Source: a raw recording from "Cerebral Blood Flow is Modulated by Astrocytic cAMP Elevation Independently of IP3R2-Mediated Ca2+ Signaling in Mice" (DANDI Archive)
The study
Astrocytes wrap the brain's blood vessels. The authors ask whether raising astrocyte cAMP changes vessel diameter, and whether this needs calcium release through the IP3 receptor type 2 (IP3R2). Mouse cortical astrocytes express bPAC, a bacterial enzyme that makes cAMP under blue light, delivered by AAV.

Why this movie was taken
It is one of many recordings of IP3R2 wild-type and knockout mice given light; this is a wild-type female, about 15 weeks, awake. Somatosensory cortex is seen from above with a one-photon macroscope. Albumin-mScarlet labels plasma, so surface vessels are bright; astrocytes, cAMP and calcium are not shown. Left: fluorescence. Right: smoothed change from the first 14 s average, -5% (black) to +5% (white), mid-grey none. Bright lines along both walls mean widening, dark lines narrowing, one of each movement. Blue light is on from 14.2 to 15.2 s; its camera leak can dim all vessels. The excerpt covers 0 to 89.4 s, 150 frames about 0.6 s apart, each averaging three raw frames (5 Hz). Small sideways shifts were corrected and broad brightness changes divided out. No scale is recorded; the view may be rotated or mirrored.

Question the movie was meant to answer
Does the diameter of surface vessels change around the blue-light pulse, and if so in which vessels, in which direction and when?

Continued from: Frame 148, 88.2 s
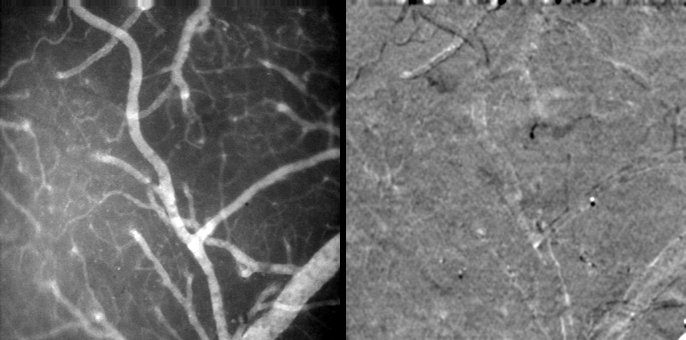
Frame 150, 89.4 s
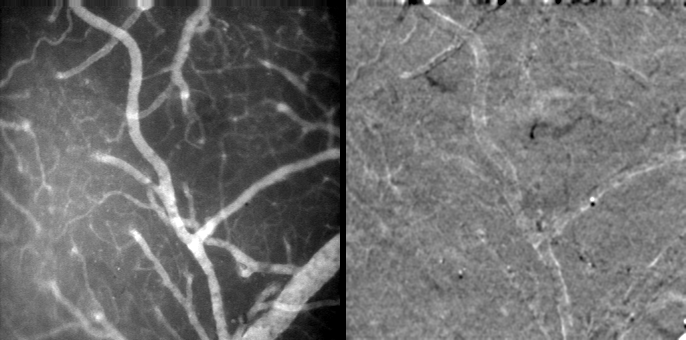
The arterial tree dilates again, so the narrowing at 88.2 s was only a brief trough, and the recording ends with smooth muscle tone still cycling. By 88.8 s the uppermost trunk has nearly regained baseline width, while the right-hand branch has one dark and one bright wall, showing some displacement. By 89.4 s the tree is about 2 to 6% wide: paired bright walls mark the upper trunk, and the outer right-hand branch brightens across its lumen. The trunk below the junction had not yet lost its earlier dilation and stays about 5% wide, so it hardly takes part in this swing.

The winding vessel turns from dark to faintly bright, and the small vessel crossing the probable vein loses its darkening, again fitting a shared drive. The vein's brightening fades as the artery widens, as it does in tissue without large vessels, so it says nothing about filling.

Overall, the artery and its probable small relatives change calibre, both before and after the light, and the vein widened only slightly and slowly. Only the roughly 10 s dilation starting about 5 s after pulse onset stands out, by duration; this recording alone cannot attribute it to astrocyte cAMP.

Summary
Pial arteries set cortical blood supply through smooth muscle tone. Here a branching vessel, probably an artery, repeatedly changed calibre along its connected branches, by up to 13% below and 23% above baseline, while the broadest vessel, probably a vein, changed by under 3%. The tree was narrow at 0 s and wide at 6.0 to 7.2 s and 10.2 to 11.4 s, all before light. It was narrowing around the pulse (14.2 to 15.2 s), then widened briefly at 15.6 s. From 19.2 s to about 31 s it stayed mostly wide, with troughs near rather than below baseline. Constriction returned from 31.8 s. Further strong dilations came at 39.6 to 41.4, 57.6 to 60.6 and 86.4 to 87.0 s, and constrictions at 46.8, 49.2, 73.2 and 83.4 s. The tree was widening modestly again at 89.4 s. Smooth muscle probably kept cycling under arousal or intrinsic vasomotion, with one longer relaxation after the light. Displacement and pressure changes probably add to some edge changes; a focus shift does not explain the main swings, since the veins do not share them.

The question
Partly. The probable artery, its branches and perhaps smaller arteries change diameter in both directions. The probable vein shows no fast swings, but widens slowly by about 2.5%, widest near 30 to 34 s, and returns to baseline by about 73 s; this is probably passive. The candidate light response is arterial dilation from 19.2 s, about 5 s after pulse onset, strongest at 23.4 and 27.6 s and with a raised floor at 24.6 and 28.8 s. It ends by 31.8 s. Its duration sets it apart: over its best 10 s the tree averages 9% wide, against 4% around 58 s. Swings before light and strong dilations at 40.8, 58.8 and 87.0 s show that light is not needed; in other awake mice, locomotion alone dilates such arteries by about 20% (PMC7556878). A second recording of this mouse does not repeat the timing: its arteries dilate for about 2 s right after the pulse, and similarly near 3 and 34 s. The dimming at 14.4 s includes light leak, though the artery was also narrow. Strong blue light can dilate surface arterioles without any light-sensitive protein (PMC5290324). One recording cannot attribute the dilation to astrocyte cAMP or test IP3R2; repeated trials, no-bPAC controls and knockouts are needed.

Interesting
1. The trunk below the junction often recovers or loses dilation last (28.8, 42.0, 55.8, 61.8, 86.4 s), by about 0.2 s on average, and has the largest slow dilations, up to 23%. Its smooth muscle may respond more slowly. Moderately sure of the lag, unsure of the cause, since it is shorter than the frame interval and order varied at 49.2 s. Test: faster diameter measurements along the tree, with smooth muscle calcium imaging.

2. Arterial swings often recur every 2 to 5 s on top of slower ones, faster than the 0.05 to 0.25 Hz usually called vasomotion (PMC12361817). They could reflect arousal or pressure, or breathing at 1 to 2 Hz undersampled here. Fairly sure they occur, unsure of their source. Test: faster imaging with pupil, movement, breathing and heartbeat recordings, and comparison under anaesthesia.

3. One limb of a small capillary loop, just beyond a blunt-ended vessel in the upper field, loses plasma signal abruptly between 21.0 and 22.2 s and stays dim to the end, while the other limb is unchanged. Red cells may have entered a limb that had carried mostly plasma, or packed there in a stall. The sharp step in one limb argues against focus or alignment; the cause is uncertain, and its timing during the dilation may be chance. Test: two-photon line scans of red cell flow.

